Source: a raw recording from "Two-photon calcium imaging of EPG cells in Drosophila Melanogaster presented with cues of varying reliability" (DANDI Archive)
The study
The authors image EPG head-direction (compass) neurons in head-fixed adult Drosophila walking on an air-supported ball, with a visual stripe and/or wind as direction cues. They ask how cue reliability shapes the head-direction signal and how cues are combined and learned.

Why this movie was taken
It is one of many recordings, not chosen for what it shows, so it may be uneventful. A female (60D05/GCaMP7f) is in closed loop: the cue moves with her turns. The bright stripe is alone until 19.8 s (end of a 589 s block), then wind alone, before any cue conflict. GCaMP7f brightens with calcium. The protocerebral bridge runs across the frame; each half maps the full circle of directions. Top: fluorescence, mean of 12 planes. Bottom: rise above each pixel's 20th percentile in the clip, smoothed more; leftover brain movement also shows. Clip 0 to 59.48 s, 183 frames, about 0.33 s apart, each averaging 3 volumes; depth is lost. Rotated, possibly mirrored, motion-corrected in plane; fixed contrast; scale not recorded. Ball heading, sampled every 1.5 s: constant 0 to 13.5 s; -88 degrees by 19.5 s; -10 at 24 s; small turns until 46.5 s; 129 at 49.5 s; 140 from 52.5 to 57 s; 44 at 58.5 s.

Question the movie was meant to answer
Where is activity in the bridge over time, and does its position or brightness change with the fly's turns or the cue switch?

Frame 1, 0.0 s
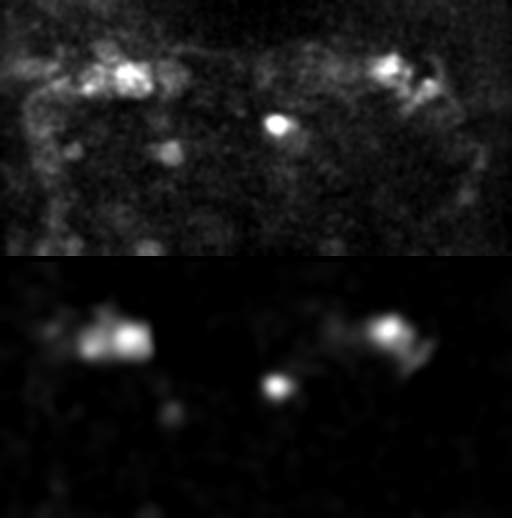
EPG neurons are the fly's compass. In other work, each receives input in one sector of the ring-shaped ellipsoid body and sends its axon to a bridge glomerulus, so one bump of activity on the ring appears as two in the bridge, one per half. Recurrent excitation and broad inhibition, partly through Delta7 neurons in the bridge, keep the bump compact. PEN neurons shift it when the fly turns, and ring neurons carrying visual or wind information tie it to external cues through plastic inhibitory synapses. The experiment will replace the stripe with wind and ask whether the bump keeps its strength and still follows her turns.

For now the compass holds one heading, with the stripe present and the ball heading constant. GCaMP7f is bright in a pair of neighbouring glomeruli in one half and in a matching patch, with a weaker lateral extension, in the other; the medial bridge is nearly quiet. The lower panel shows these sites are above their own low level for the clip, so this is calcium activity rather than just dense labelling. The compact bright spot below the bridge near the midline is probably an active EPG cell body, or a neurite seen end-on, rather than a third bump.

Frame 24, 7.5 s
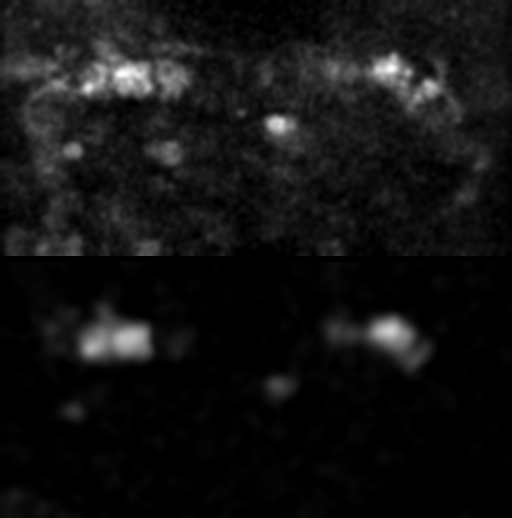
The compass still holds the same heading, as expected while the ball heading stays constant, but its peak has weakened. GCaMP7f remains highest in the same glomeruli of both halves, while the brightest glomerulus of the first half's pair dims over the first two seconds until its neighbour nearly matches it; the second half's peak falls only slightly. In other work the EPG bump grows with walking and turning speed (PMC5440168), so she is probably standing and giving the ring less drive.

Around 1.0 s the activity briefly tilts medially in the first half and laterally in the second, by 20 to 25 degrees of the circle, and is back by 1.6 s. A smaller lean the other way, under 10 degrees, follows at 3.9 s. Each time both halves shift in the same direction along the bridge, as expected if a single ring bump wobbles by less than one glomerulus, and neither wobble becomes a lasting shift.

The spot near the midline fades over seconds, too slowly for GCaMP7f decay alone. Its cell is probably becoming less active, although slight movement in depth could contribute.

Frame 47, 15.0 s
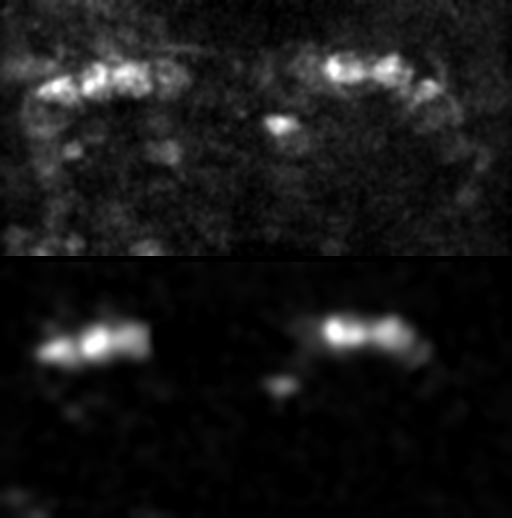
The compass bump starts to move as the fly begins to turn. Until 13.7 s the same glomeruli stay active with only small flicker, matching the constant ball heading. Both copies then brighten from about 14.1 s, lean briefly the other way at 14.7 s, and by 15.0 s GCaMP7f has risen in the next lateral glomerulus of one half and become brightest in the next medial glomerulus of the other. Both bumps have stepped in the same direction along the bridge, by about half a glomerulus (roughly 20 degrees of the circle from the held heading).

The ball heading leaves its constant value after 13.5 s and reads 8 degrees at 15.0 s, so turn-driven PEN input is probably pushing the ring bump toward the neighbouring sector. The stripe is still on and moves with her turns, so visual input could contribute.

The older glomeruli stay lit, either from slow GCaMP7f decay or because the bump is briefly wider. The brightening in both halves begins before the step, supporting the idea that she had been standing and that movement restores drive to the ring. The midline spot brightens too, which favours neuronal activity there over a passive fade.

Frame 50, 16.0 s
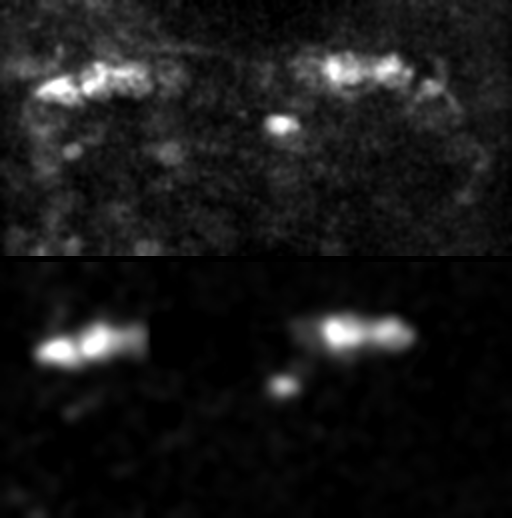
The compass bump continues in the direction it began, but slowly, completing only part of a step. In the first half, GCaMP7f in the newly recruited lateral glomerulus dips at 15.7 s, then climbs by 16.0 s to rival its neighbour, while the trailing medial glomerulus is weaker than at 15.0 s. In the other half the medial glomerulus stays brightest, and the lateral edge fades mostly within the first 0.4 s.

Gain at the leading edge with loss at the trailing edge, matched across both halves, fits a single ring bump being shifted rather than a general rise in drive. Probably PEN input excites the sector ahead while broad inhibition silences the one behind. Each bump still spans about two glomeruli, so the ring probably encodes a heading between sectors, although GCaMP7f decay may prolong the trailing signal.

The midline spot brightens further, but it was also bright at the old heading, so its activity does not simply follow bump position.

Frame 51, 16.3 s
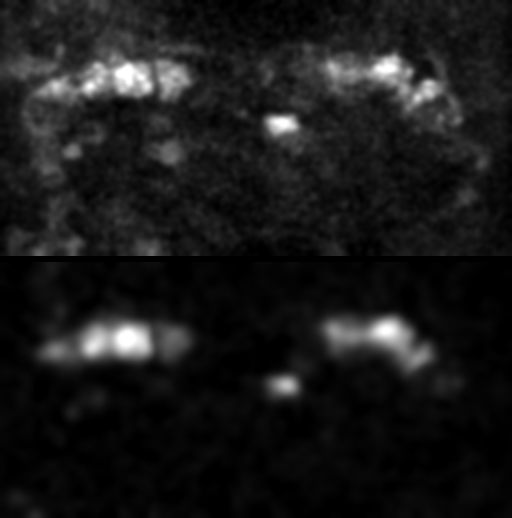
The compass bump reverses, moving back by about three quarters of a glomerulus in both halves within a single 0.33 s frame. In the first half, GCaMP7f drops sharply in the lateral glomerulus that had just been recruited. The trailing medial glomerulus becomes brightest, and the next one medially rises too. In the other half the medial glomerulus dims while its lateral neighbour takes over the peak and the glomerulus beyond it brightens.

The matched shift fits one ring bump moving 30 to 35 degrees, about 100 degrees per second, so the fly has probably made a quick turn the other way, driving the opposite set of PEN neurons. The stripe pulling the bump back is an alternative; heading samples 1.5 s apart cannot separate them.

The abrupt loss suggests broad inhibition shuts off the abandoned sector; the wider spread may be motion blur plus GCaMP7f decay. The earlier step was thus a brief excursion, not the start of a sustained shift. The midline spot stays bright, but a slow cell-body signal could not be expected to follow so fast a move.

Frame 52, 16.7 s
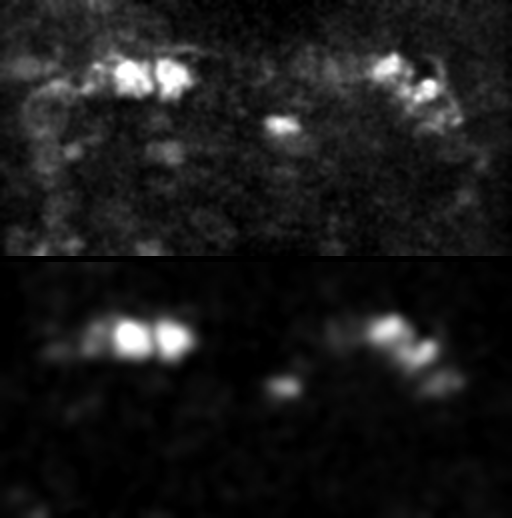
The compass bump keeps moving in the reversed direction by up to another glomerulus and now appears to have passed its starting heading. In the first half, the previously dim medial glomerulus fills with GCaMP7f to match its bright neighbour, while the lateral ones fade. In the other half the medial glomerulus nearly goes quiet, the lateral neighbour brightens and the next one out lights up.

The continued motion beyond the old heading favours a real turn, with PEN input pushing the bump, over simple relaxation back to it. The stripe moves with her turns, so visual input may be pushing the same way.

In the first half, activity narrows from a four-glomerulus spread to mainly two, brighter than before. Broad inhibition has probably cleared the trailing sectors, and the earlier spread was mostly the bump caught in transit. The weaker rise in the other half shows that the two copies need not be equally strong. The midline spot dims only slightly.

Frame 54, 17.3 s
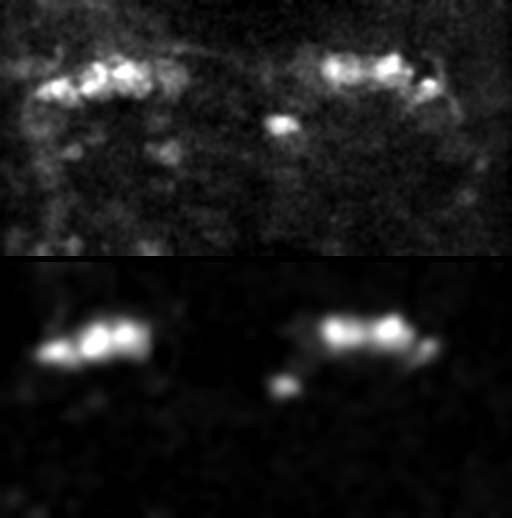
The compass bump swings back, moving in the direction of its first step and returning to roughly where it sat before the reversal. It starts slowly: by 17.0 s the trailing edge fades in both halves, with GCaMP7f falling in the medial glomerulus of the first half and the outermost lateral one of the second. Then, within one frame, the leading glomeruli light up, two lateral ones in the first half and a medial one in the second. The bump moves about one to one and a half glomeruli, mostly in the last 0.33 s.

Fast, matched swings both ways probably reflect quick turns left and right, with opposite PEN populations winning in turn; the moving stripe could contribute. The earlier step therefore no longer looks like a mere excursion, because the bump has come back to it.

Each copy now spans about three glomeruli, probably blur plus GCaMP7f decay. The second half's copy has strengthened, so its weakness at 16.7 s was not fixed.

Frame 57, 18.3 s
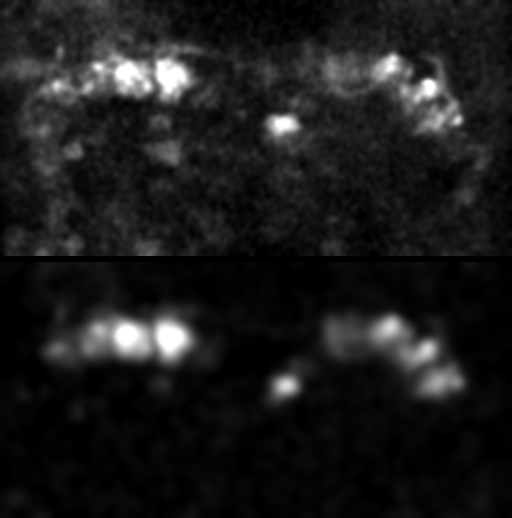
The compass bump reverses again, after first finishing its swing in the opposite direction. By 17.6 s GCaMP7f shifts to the two lateral glomeruli of the first half and toward the medial one of the second. At 18.0 s both copies begin to slip back slightly. Within the next frame the bump moves just over one glomerulus: activity collapses in the abandoned sectors while the next medial glomerulus of the first half and more lateral glomeruli of the second light up.

That is roughly 45 to 60 degrees in about 0.33 s, near 160 degrees per second, probably a fast turn driving PEN input, though a slide and a jump would look alike here. The bump lands near its 16.7 s position, so it is alternating between two headings, and the stripe may help fix where it settles. The cue switch cannot be the cause, because the stripe is still on.

The second half's copy is again weaker and broader on this side. The midline spot stays bright throughout.

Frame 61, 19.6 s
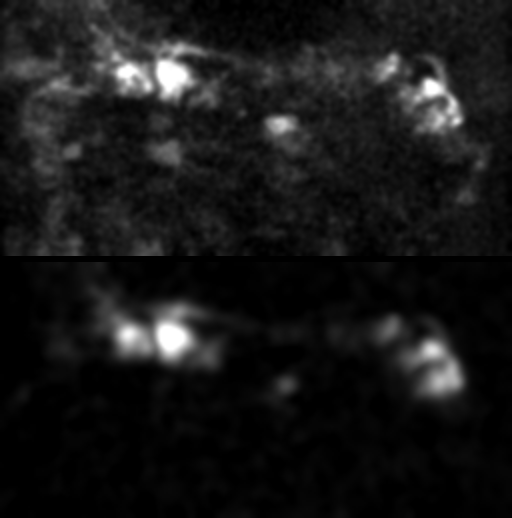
The compass bump completes its jump and then holds. By 18.6 s GCaMP7f drops in the outer lateral glomeruli of the first half and in the medial ones of the second. Activity now centres on the medial glomerulus of the first half's bright pair, with a faint neighbour further medially, and on two more lateral glomeruli of the second, short of its outer end. The matched step is less than one glomerulus, and the bump then barely moves, so she has probably stopped turning, leaving recurrent excitation and the stripe to hold the heading. The bump now sits 65 to 75 degrees from its start, which fits the ball's net change to -88 degrees.

The second half's breadth at 18.3 s was thus mostly transit blur and GCaMP7f decay. Thin processes above the first half's bump become visible, probably neurites of active EPG cells; structures away from the bridge keep their brightness and place, which argues against a depth shift.

The midline spot fades steadily while the bump holds; slow cell-body calcium could make it lag a heading now abandoned, so it may be tuned after all.

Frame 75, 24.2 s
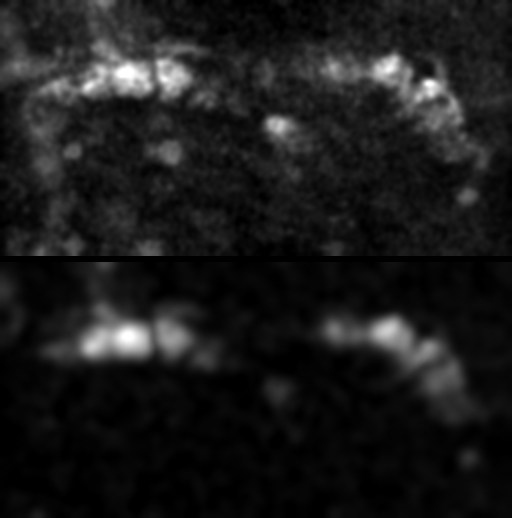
The compass keeps its bump through the switch from stripe to wind, first holding the heading while fading, then moving back. GCaMP7f was already falling in the same glomeruli of both halves before the stripe went off, and it declines smoothly across the switch, to about 30% below its 18.6 s level by 22.5 s. The ball is constant from 19.5 to 22.5 s, and a weak bump was also seen at rest with the stripe on, so standing still explains the fade better than loss of the stripe.

Near 23.5 s the bump rebrightens after leaning slightly further medially in the first half and laterally in the second. By 24.2 s it has swung the other way by just over one glomerulus, within one frame: lateral glomeruli light up in the first half and medial ones in the second, while the abandoned sites dim. The ball's change from -88 to -10 degrees agrees in direction and roughly in size, so PEN input from her turn probably moved the bump; wind may contribute. The ball already reads -10 at 24.0 s, so the bump trails it slightly, as EPG activity often does in other work (PMC12724720).

Each copy is broad, probably caught in transit with GCaMP7f decay. The midline spot stays weak, but a return this brief does not test the tuning of a slow cell-body signal.

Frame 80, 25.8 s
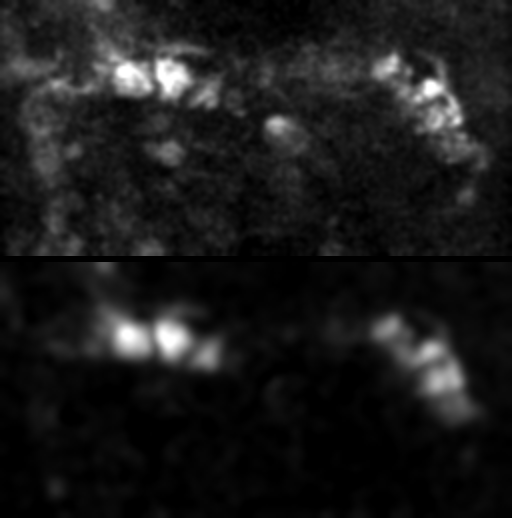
The compass bump moves back and forth under wind alone, and the net result is a return of more than one glomerulus toward the heading it had just left. It first completes its swing: by 24.5 s GCaMP7f strengthens laterally in the first half and medially in the second, while the opposite edges weaken, supporting the idea that it was in transit at 24.2 s. By 24.8 s it has moved partway back, then leans slightly toward its 24.2 s position until 25.5 s. Within the last frame it shifts back by nearly a glomerulus. The lateral edge of the first half nearly goes quiet as its medial glomeruli brighten, while activity in the second half moves outward.

These matched shifts fit one ring bump. Quick turns acting through PEN input could cause them, but the ball reads -10 and -8 degrees at 24.0 and 25.5 s, so no net turn is recorded for most of this return of about 60 degrees. Adjustment by wind, or drift under a weaker cue, is therefore also possible.

Both copies remain strong, so the fade around the switch was not a lasting loss of drive. The midline spot weakens further.

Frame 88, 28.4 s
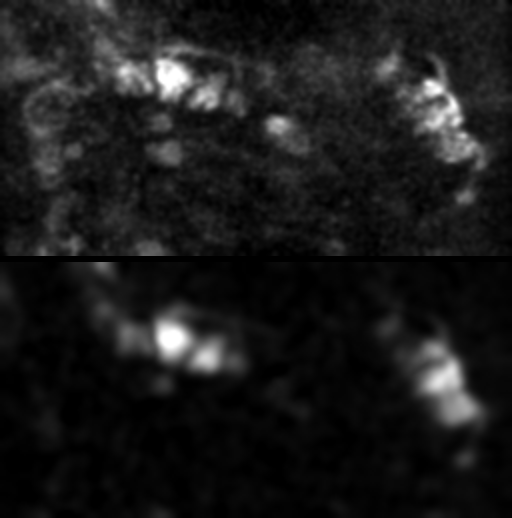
The compass bump creeps on in the direction it had just taken, shifting about two thirds of a glomerulus over 2.6 s, far slower than the earlier jumps. In the first half, GCaMP7f falls in the lateral member of the bright pair while the next medial glomerulus rises. In the second half, the medial end fades and a more lateral glomerulus strengthens. A brief partial return by 28.1 s is undone by 28.4 s. The second half's dip near 26.5 s is shared with spots away from the bridge, so brain movement probably caused it.

The bump has now gone 35 to 40 degrees beyond its 19.6 s position, when the ball read about -88 degrees, yet the ball stays between -8 and -26. Turning therefore does not explain where the bump has come to rest. Wind input may be re-anchoring it, or it may be drifting with weaker constraint; sparse heading samples leave this open.

Small spots below both active regions brighten, probably cell bodies or neurites of recruited EPG cells. The midline spot stays weak.

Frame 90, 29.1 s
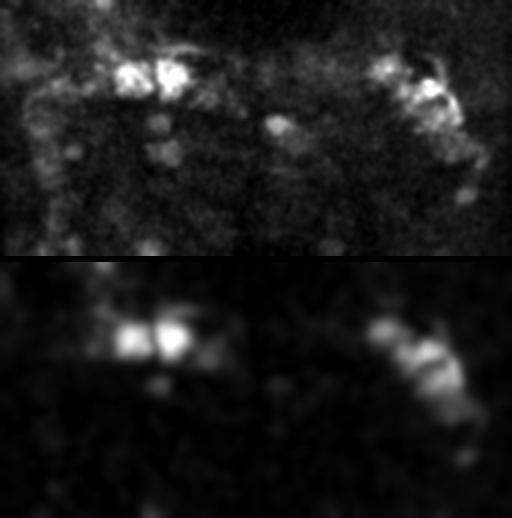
The compass bump reverses its slow creep, sliding nearly one glomerulus back over 0.66 s. In the first half, GCaMP7f rises in the lateral glomerulus while the medial one falls strongly, and the glomerulus between them stays bright. In the second half the medial end brightens as the lateral end fades. At 28.8 s both flanks of the first half are partly lit, so this shift passes through an intermediate position rather than jumping.

Gain ahead and loss behind, matched in both halves, fits PEN input moving one ring bump while broad inhibition clears the sector left behind. A small turn is probably the cause: the ball shifts in the matching direction, from -16 to -4 degrees between 28.5 and 30 s, although by less than the bump; wind feedback could also contribute. The slide brings the bump back to about its 19.6 s position, although the ball now reads some 80 degrees away from its value then, so the altered link between bump and ball persists even as the bump moves.

Drive stays strong. The spots below the bridge change little, so they do not simply follow the bump at this speed, perhaps because cell-body calcium is slower.

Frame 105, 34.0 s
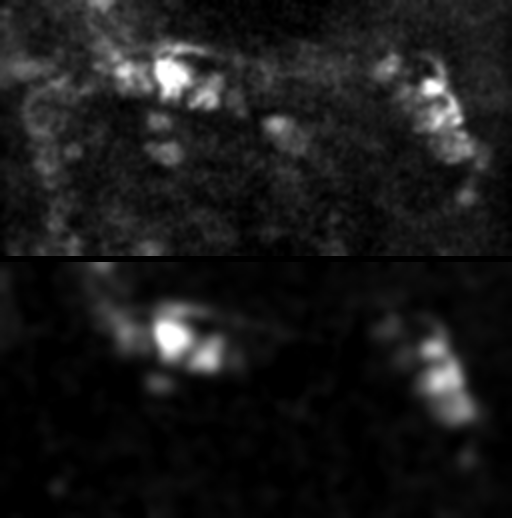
The compass bump wavers around one heading under wind alone, then swings about one glomerulus in the direction of its 25.8 to 28.4 s creep. By 30.1 s it leans laterally in the first half and medially in the second, then recovers. By 32.4 s it leans the other way, and by 33.0 s it has swung back laterally. The largest shift comes last, about 45 degrees within 1.0 s: in the first half GCaMP7f collapses in the lateral member of the bright pair as the next medial glomerulus lights up, while in the second half activity leaves the medial end for the outer glomeruli.

The ball turns from 19 to -34 degrees between 33.0 and 34.5 s, matching this last swing in direction and size, so PEN input from a turn probably drove it and the compass still follows her turns without the stripe. Yet the bump sits again near its 28.4 s position, about 70 degrees beyond the place its earlier link to the ball would predict. Wind anchoring at a new offset and slow drift both remain possible.

The second half's copy is weak at 33.3 and 33.7 s, but spots away from the bridge dim in the same frames, so brain movement explains this better than a neural difference between the halves.

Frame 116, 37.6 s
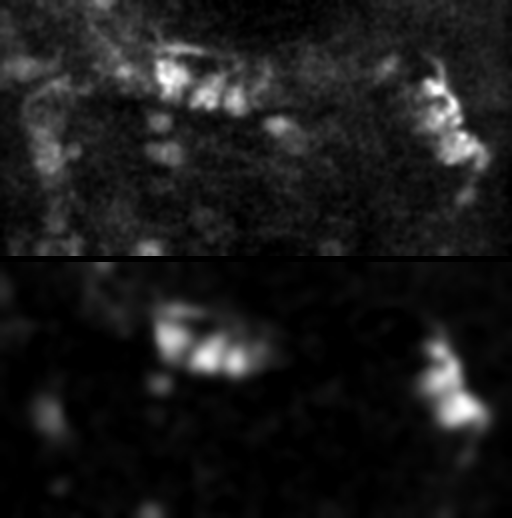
The compass bump first leans back, then moves on in its earlier direction, ending further along than at any earlier point in the clip. At 35.3 s GCaMP7f rises laterally in the first half and medially in the second. By 35.9 s this has largely reversed, and a weaker lean follows at 36.3 s. Then, over about 1.3 s, the first half recruits the next medial glomeruli as its former lateral peak dims, while the outer lateral glomeruli of the second half become brightest. The net shift since 34.0 s is a little over half a glomerulus.

By 37.6 s the far lateral end of the first half also lights up. Because each half maps a full circle, this may be the bump's leading edge wrapping round from the medial end, though one frame cannot confirm it.

The final move, about 25 to 30 degrees, fits the ball's turn from -2 to -24 between 36.0 and 37.5 s. The ball's turn from -34 to -2 just before produced only a passing lean, however. The bump thus follows some turns while its link to the ball slips: it was within about 20 degrees of the ball's prediction at 19.6 s and is now about 110 degrees beyond it, through wind-driven re-anchoring or drift.

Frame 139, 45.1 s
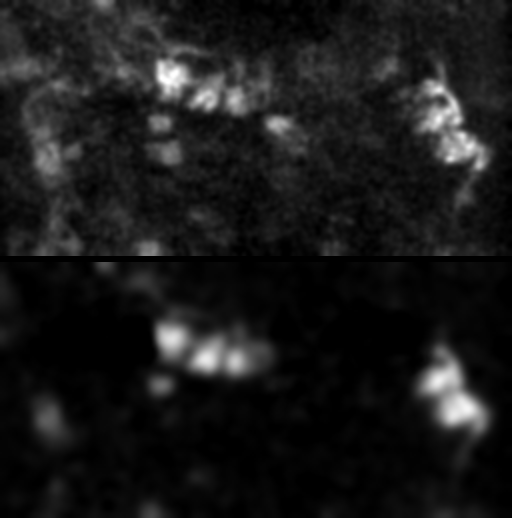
The compass now holds its new heading for about 7.5 s with wind as the only cue. GCaMP7f stays in the same three medial glomeruli of the first half and the same outer lateral glomeruli of the second. Only their relative brightness wavers, by about half a glomerulus at most. The peak does not fade as it did early in the clip, so the ring probably keeps its drive without the stripe.

A steady bump fits the ball's small turns. Recurrent excitation could hold it alone, or wind input could pin it, so stability does not prove anchoring. Because the displaced position lasts, the shifted link between bump and ball heading looks less like a passing excursion.

The first half's far lateral end stays lit and tends to brighten as the trio's lateral member dims, so its activity at 37.6 s was not a one-frame flicker. That exchange between the two flanks is what one bump rocking across the map's edge would produce, which favours wrapping. The second half's medial end remains almost quiet, so its own copy shows no wrapped edge yet.

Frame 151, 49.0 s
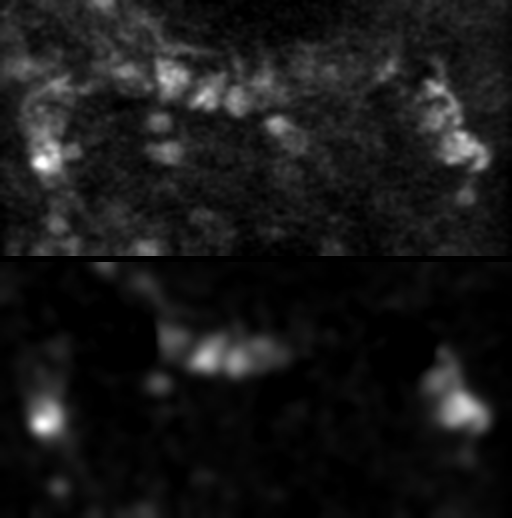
The compass bump wavers until about 47.7 s, then leans slightly further in its earlier direction, across the end of the bridge. Until then, the lateral member of the first half's active trio dims and recovers repeatedly. By 48.4 s its GCaMP7f collapses, recovering only slightly by 49.0 s, while the far lateral glomerulus of that half brightens to rival the strongest sites. In the second half the inner glomerulus of the active pair fades while the outer one persists. The net shift is only about a third of a glomerulus.

Trailing loss in both halves, paired with gain at the first half's opposite end, fits one ring bump wrapped across the map's edge. A weak rise near the midline could be the second copy's wrapped edge or the first half's most medial glomerulus.

This small lean does not follow her turn. The ball goes from 3 degrees at 46.5 s to 49 at 48.0 and 129 at 49.5, which should move the bump two to three glomeruli the other way, as the turn near 24 s did. Because the heading counts cumulative turning, a turn the long way round is unlikely. Either PEN drive is failing to shift the bump or something, perhaps wind input, is holding it in place.

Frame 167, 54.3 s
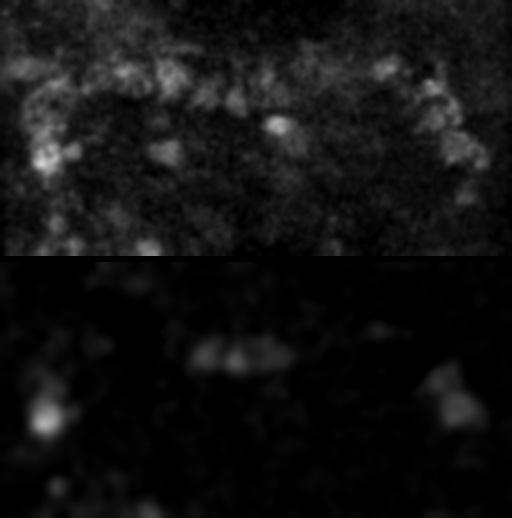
The compass first leans back by less than one glomerulus, then holds its heading while losing strength. From 49.3 to 50.0 s GCaMP7f recovers in the lateral member of the first half's trio, and by 50.0 s in the inner glomerulus of the second half's pair. The second half was already dimming by about 49 s, and from about 50 s all active sites fade together, with small flickers between the same glomeruli. By 54.3 s the trio's lateral member is nearly silent, while the far lateral glomerulus stays brightest.

The ball slows to a stop, reading 139 degrees at 51 s and constant from 52.5 s, so she is probably standing and giving the ring less drive. A similar fade occurred around 20 s, beginning with the stripe on, so it need not reflect poorer wind information. Its course over seconds is too slow for GCaMP7f decay alone. The early dimming of the second half, while the ball was still turning, shows that turning alone does not guarantee a strong bump.

The ball has turned about 135 degrees since 46.5 s, yet no matching shift of about three glomeruli appears. The compass has therefore failed to follow this turn, which changes its link to the ball far more than the earlier slips did.

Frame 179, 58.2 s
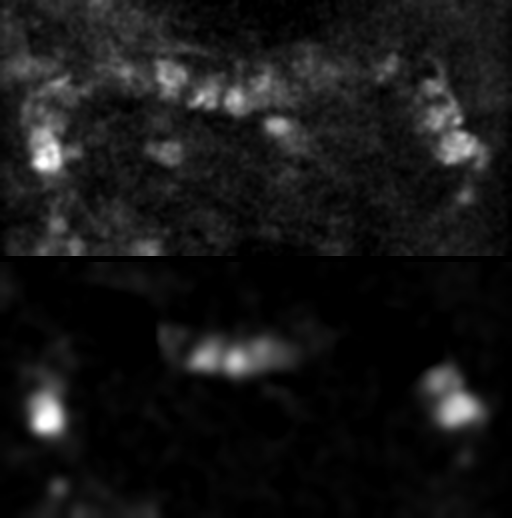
The compass regains its drive abruptly while keeping almost the same heading. Until about 57.5 s the bump stays weak in the same glomeruli, flickering slightly, as expected while the ball heading is constant. Within the next 0.7 s, GCaMP7f rises strongly in the first half's far lateral glomerulus and two medial ones, and in both outer glomeruli of the second half. The midline spot and the trio's lateral member barely brighten, so this is neural activity at the bump rather than a general signal change.

The ball changes from 140 to 44 degrees between 57 and 58.5 s, so movement has probably restored excitation to the ring. This supports the view that she had been standing, and shows that a strong bump is possible with wind alone. No shift of the expected two glomeruli is visible yet; most of the turn may follow, or the bump may lag.

The site near the midline brightens with the rest. It may be the second copy's wrapped edge, but it adjoins the first half's active glomeruli and could equally be that half's most medial member.

